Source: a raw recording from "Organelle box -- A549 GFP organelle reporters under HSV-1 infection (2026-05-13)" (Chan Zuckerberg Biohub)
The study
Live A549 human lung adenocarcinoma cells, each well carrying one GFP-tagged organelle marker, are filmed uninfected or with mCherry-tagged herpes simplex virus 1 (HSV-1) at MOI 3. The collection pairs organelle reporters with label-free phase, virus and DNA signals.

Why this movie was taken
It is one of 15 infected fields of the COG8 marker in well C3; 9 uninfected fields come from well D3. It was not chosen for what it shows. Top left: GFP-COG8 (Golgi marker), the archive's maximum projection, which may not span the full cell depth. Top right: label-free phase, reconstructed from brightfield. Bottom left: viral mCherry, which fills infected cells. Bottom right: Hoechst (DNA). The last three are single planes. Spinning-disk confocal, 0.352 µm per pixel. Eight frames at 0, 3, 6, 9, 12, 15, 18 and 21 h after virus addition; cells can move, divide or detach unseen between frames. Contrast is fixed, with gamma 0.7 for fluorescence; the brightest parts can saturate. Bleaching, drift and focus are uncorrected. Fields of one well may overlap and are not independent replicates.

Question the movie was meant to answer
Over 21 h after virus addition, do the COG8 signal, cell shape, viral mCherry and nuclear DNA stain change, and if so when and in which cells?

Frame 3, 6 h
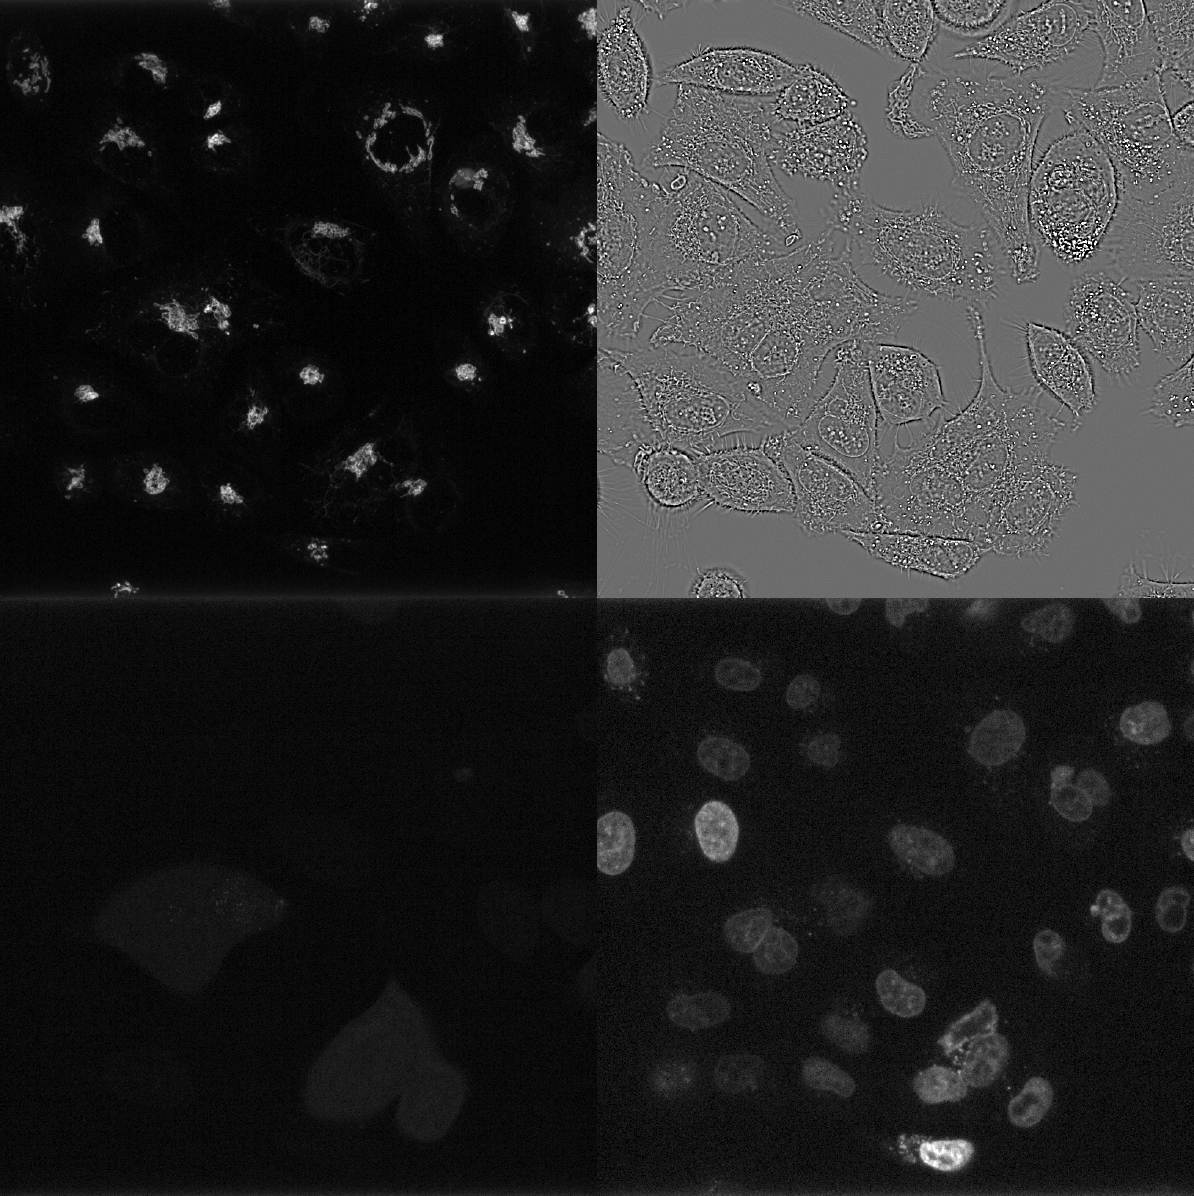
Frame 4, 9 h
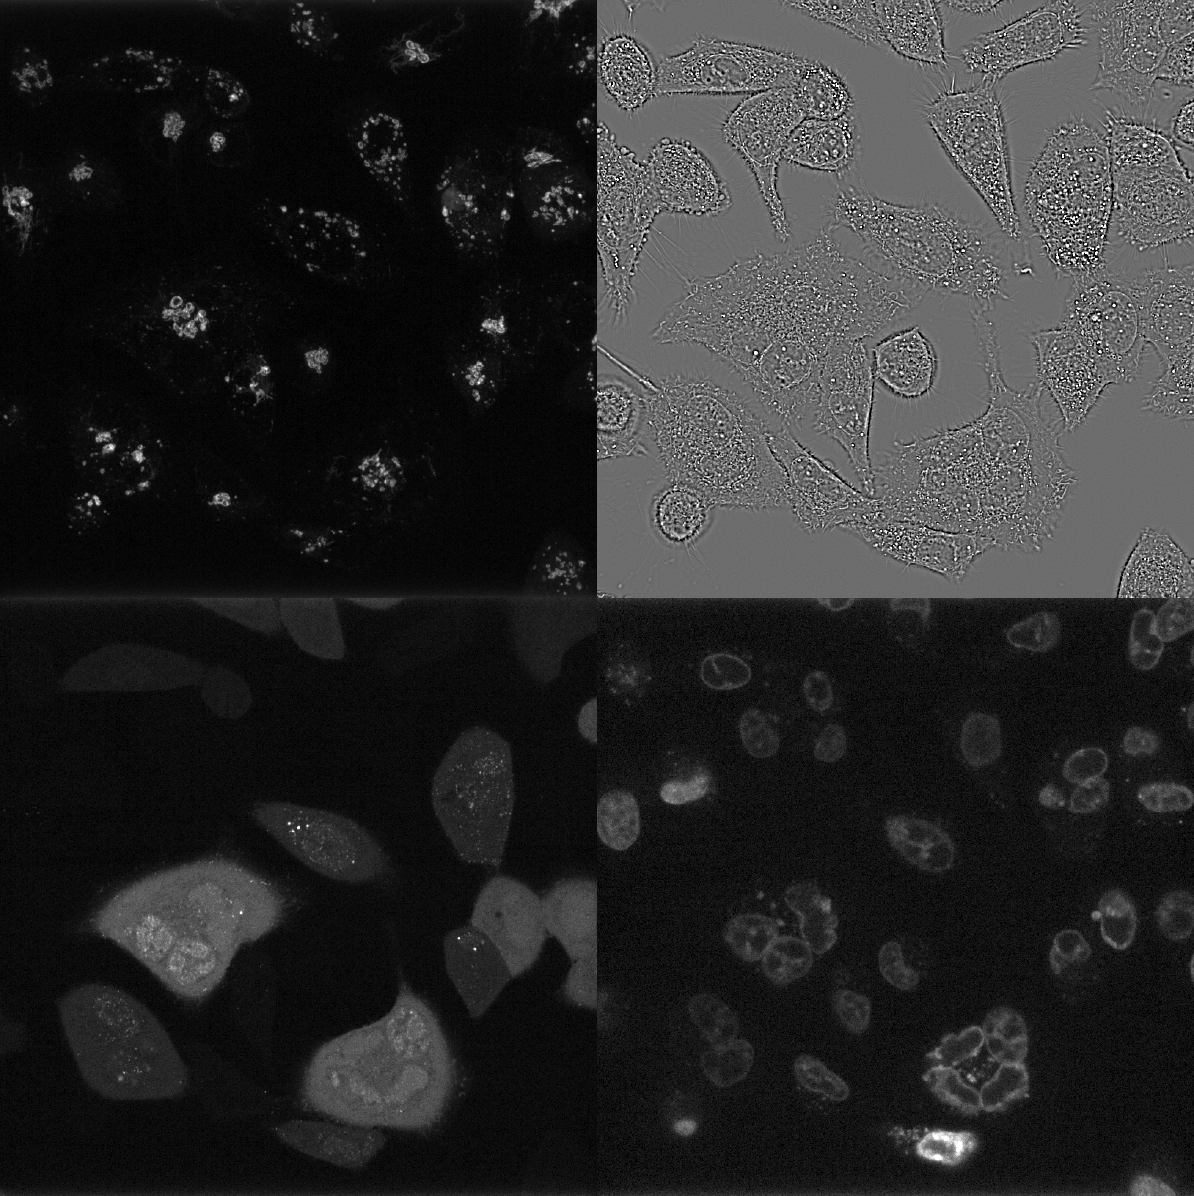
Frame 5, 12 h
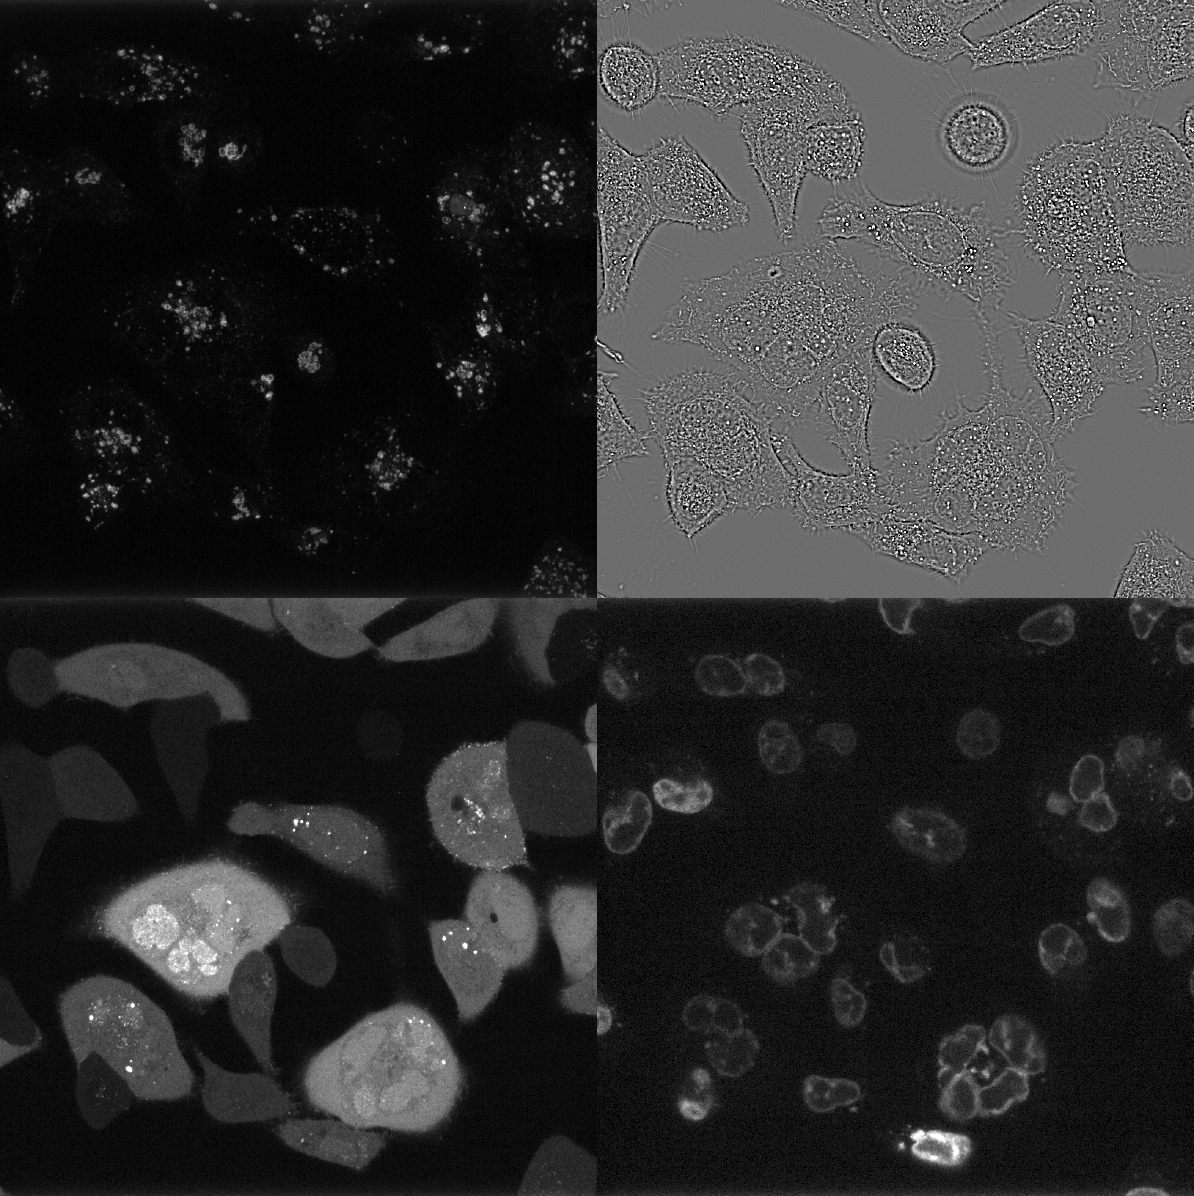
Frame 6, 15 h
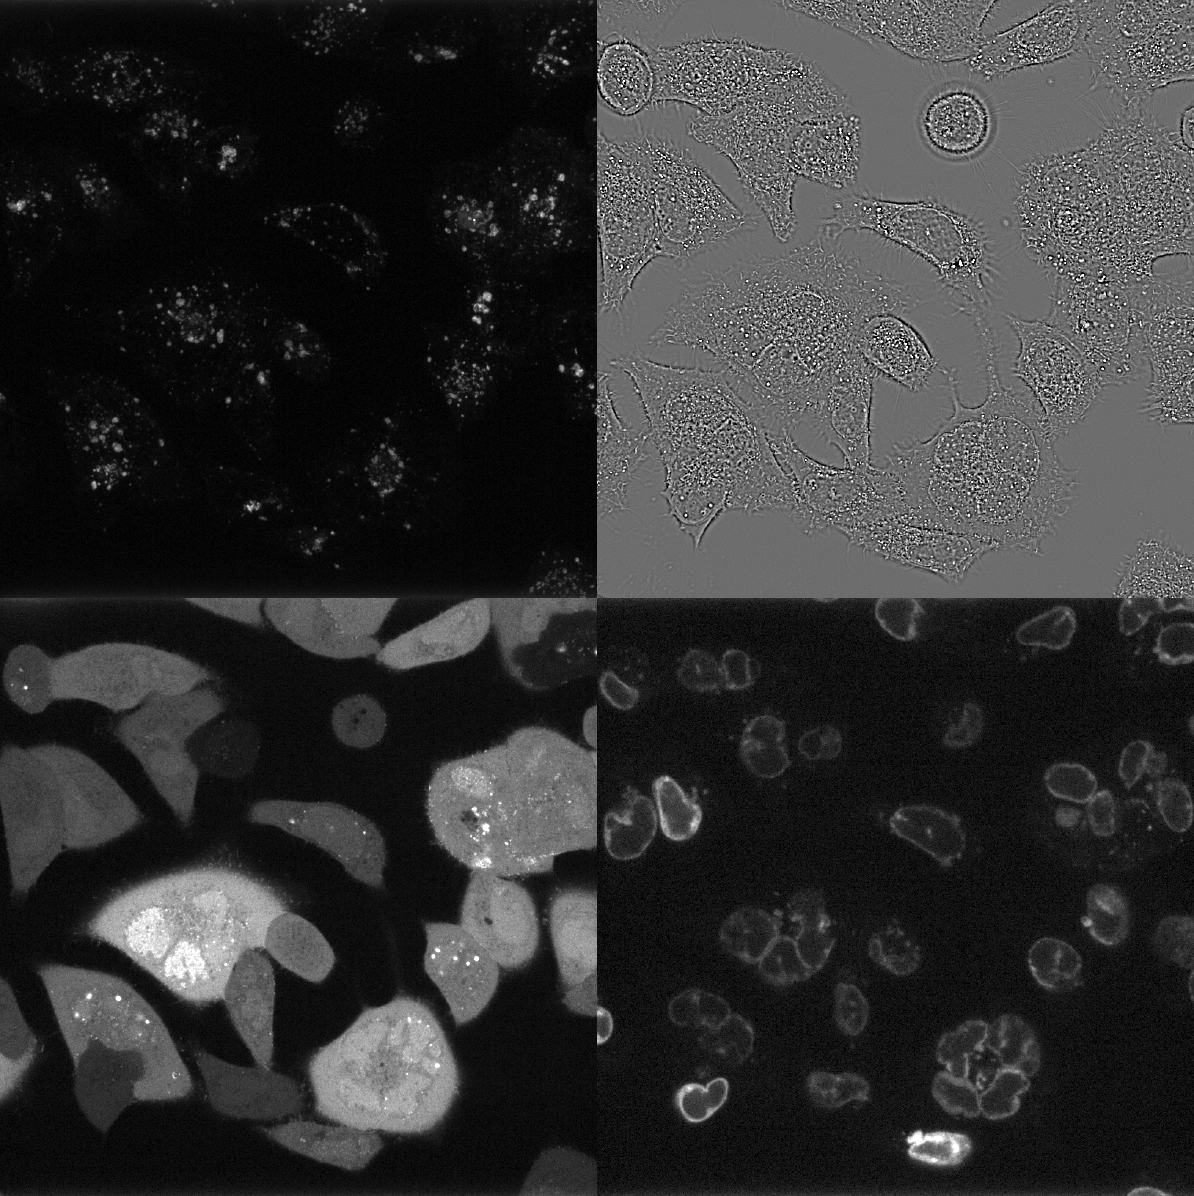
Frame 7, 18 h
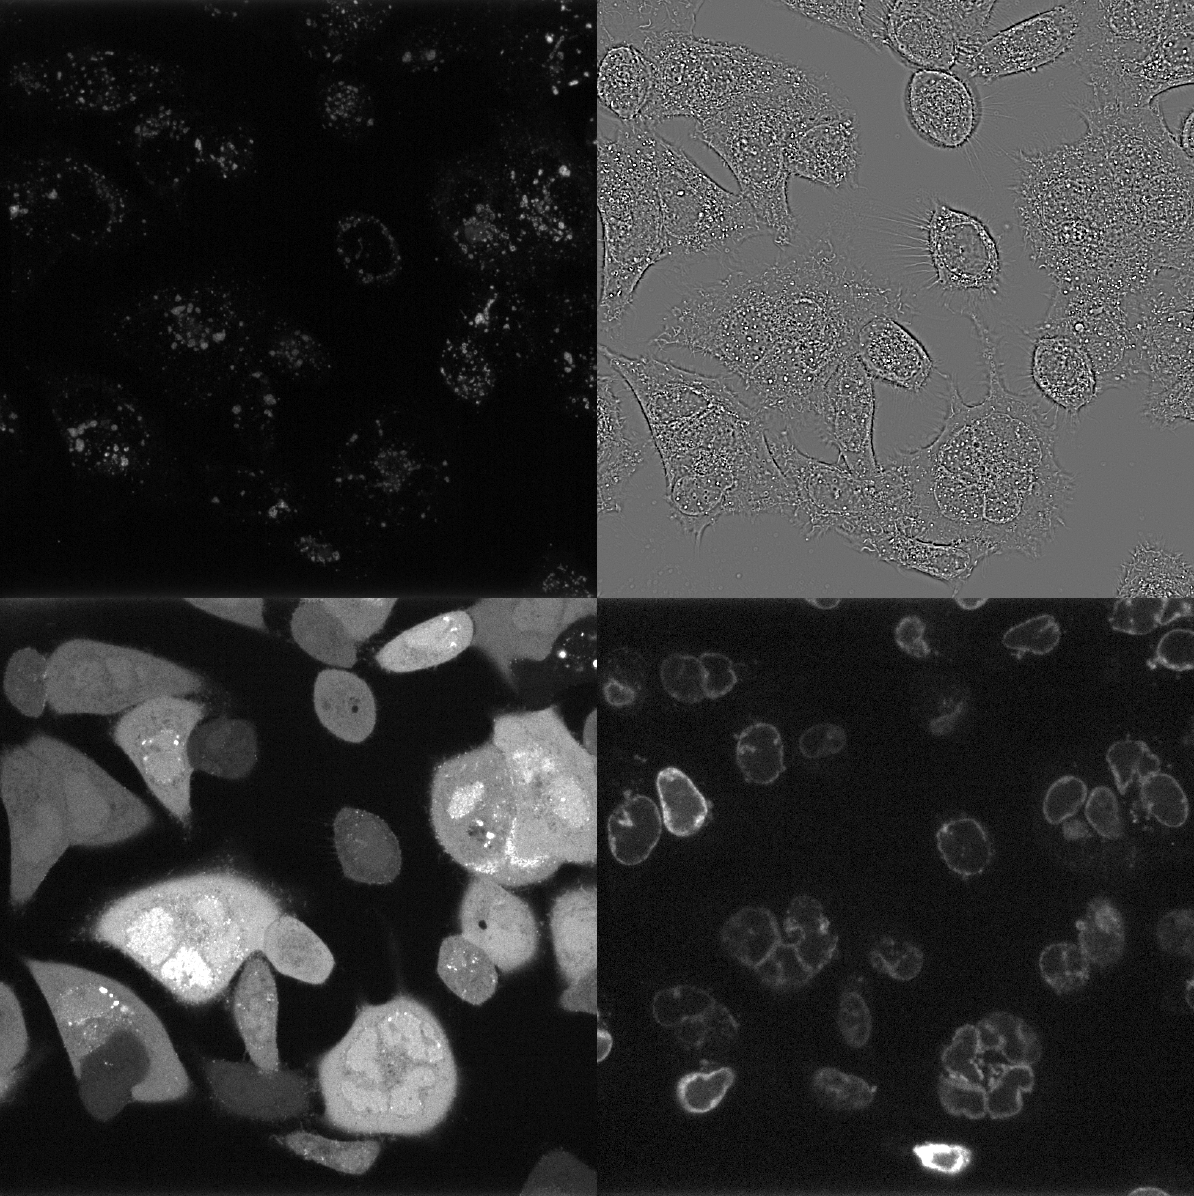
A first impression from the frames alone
Nuclei of the lower syncytium stay in a rosette after its central Golgi breaks up. Frames: several nuclei crowd around one COG8 mass at 6 h and form a rosette by 9 h. COG8 then changes from tubules to puncta, a ring-like arrangement at about 15 h and a faint diffuse centre at 18–21 h, yet the Hoechst rosette remains and a small dark-centred spot sits at its middle in mCherry. Established: in other virus-induced syncytia, microtubules and pooled centrosomes gather nuclei. Inference: the rosette is held by a shared microtubule centre that outlasts Golgi integrity, so Golgi dispersal here need not mean loss of the organising centre. The diffuse late COG8 could include mCherry bleed-through.

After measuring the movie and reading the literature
Fused cell's nuclei stay ringed around fragmenting Golgi
In one herpes-infected fused cell, about four nuclei drew together around a shared Golgi by 9 hours and stayed in a ring until 21 hours while that Golgi broke into fading specks, about half of which stayed at the centre; nothing in the movie shows what holds the ring together.

The cause proposed by the first reader cannot be tested here: there is no centrosome or microtubule marker and no microtubule-loss condition. What can be judged is the arrangement.

One fused body shows it clearly. At 6 h three nuclei abut a tubular COG8 mass, and a fourth nucleus with its own mass about 20 µm away already shares the mCherry-positive body. By 9 h about four nuclei ring a single COG8 mass, and they do so in all five frames to 21 h, with cytoplasm left outside them. Hoechst-positive granules sit in the middle throughout.

Within this stable ring the Golgi marker becomes punctate by 9 h and fades. "Breaks up" is fair; "disperses" is only half true: about half of the remaining COG8 excess lies in the central tenth of the area at 21 h. The hollow ring at 15 h is weak and depends on where the centre is put. The diffuse late centre is not mCherry bleed-through, since mCherry is lower there, but autofluorescence or Hoechst spill from the granules is not excluded. GFP is a maximum projection, so some central COG8 could lie above or below the nuclei; the Hoechst ring is a single plane and cannot come from projection.

The dark mCherry spot is no centre marker: it moves, is 5 µm off-centre at 21 h, and resembles vacuoles in other fields.

The pattern is rare. The same field has a looser three-nucleus version. None of three other infected fields has an open-centred rosette, though all three have bodies with touching nuclei; neither of two uninfected fields does. Central COG8 enrichment at 21 h was 2.6–4.7 fold in four of four measurable multinucleate bodies, but it fell from its peak in all four, and mononucleate cells could not be compared.

Inference: merging of two Golgi masses between 6 and 9 h, in two of two bodies in this field, suits microtubule-based gathering. Afterwards, active pull, Golgi remnants acting as the centre, and passive jamming predict the same images. HSV-1 dismantles microtubules in Vero cells, which argues against a lasting centre; late microtubule centres on dispersed Golgi membranes would undo the step to a Golgi-independent one.

The record reports none of this. I found no openable paper following Golgi and nuclear rosette together, and earlier syncytium work was known to me only from memory. One good example from one well: a modest lead, for which the archive's MAP4 wells are the cheapest next test.

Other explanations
1. A shared microtubule centre persists and actively holds the rosette to 21 h, about 30%. For: COG8 remnants and Hoechst granules stay central. Against: falling enrichment in several bodies, published microtubule dismantling, and organelles walled in by nuclei would also stay.
2. Golgi remnants themselves are the centre, about 15% (overlaps with 1). For: PMC11265375 discusses late microtubule centres on dispersed Golgi membranes in fibroblasts. It would contradict the reader's claim that the centre outlasts the Golgi. Against: COG8 fades sharply. Untested.
3. Packing only, about 20%. For: flat contacts between nuclei; touching nuclei without an open centre in the other infected fields. Against: merging of Golgi masses at 6–9 h.
4. Dark spot as a centrosome mark: <5%. It moves and is off-centre; in C_3_7 such a spot grows into a large round body seen in phase, and one C_3_5 body has many. A vacuole fits best.
5. mCherry bleed-through as the diffuse centre: excluded for the centre-over-periphery contrast; a small general contribution is possible, since background GFP rises about 4 linear units across mCherry bins. Autofluorescence or Hoechst spill: not excluded.
6. Projection: GFP is a maximum projection and Hoechst and mCherry are single planes, so some COG8 seen in the gap could lie above or below the nuclei. It could not create the Hoechst ring, which is a single plane in five frames, but it could inflate or blur the central COG8 and the 15 h ring.

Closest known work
Nearest opened: PMC2882321 (passages). HSV-1 ICP0 disperses microtubule networks in Vero cells and, when transfected, dissolves the microtubule-organizing centre. Same virus; different cells; no syncytial rosettes in the passages read. It weakens a lasting centre.
PMC11265375 (opened, passages): in HSV-1-infected CAD neuronal cells dynein and dynactin concentrate at the MTOC-associated assembly compartment; it cites fibroblast work on late MTOCs at dispersed Golgi membranes and Avitabile 1995 on redistribution of microtubules and Golgi. No nuclear rosettes in the passages read.
PMC10535440 (opened, passages): HSV-1 UL24 mutants form syncytial plaques; nuclear arrangement not described in the passages read.
PMC2788420 (opened, passages): centrosome proteins move to nuclei in fused muscle/U2OS heterokaryons; no virus.
PMC189685 and PMC7495378: attempted, not in the open collection.
Microtubule-gathered nuclei in other virus-induced syncytia: recalled only; no openable paper found.
Left as new: only the live 3-hourly sequence of one nuclear rosette with its Golgi marker in HSV-1-infected A549 cells.

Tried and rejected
Automatic segmentation to compare COG8 spread in mononucleate and fused cells split cells badly and is not used, so whether central retention is special to rosettes is untested. Angular mCherry matching for rosette rotation gave r of only 0.52–0.73: too weak to claim rotation or fixity. Saturation rejected (COG8 0% in the centre; mCherry at most 0.6% of the body). Repeated frames ruled out by visible change in every frame. COG8 fading may include bleaching and is not used as proof of Golgi loss. In a check the C_3_5 lower-body masks at 6 h (no mCherry yet) and 9 h (partial body), and the C_3_7 body at 21 h (no mask), are not used. The manual-centre upper-body shares of a check (0.23 and 0.28 at 18 and 21 h) are replaced by the automatic ones (0.38 and 0.36).

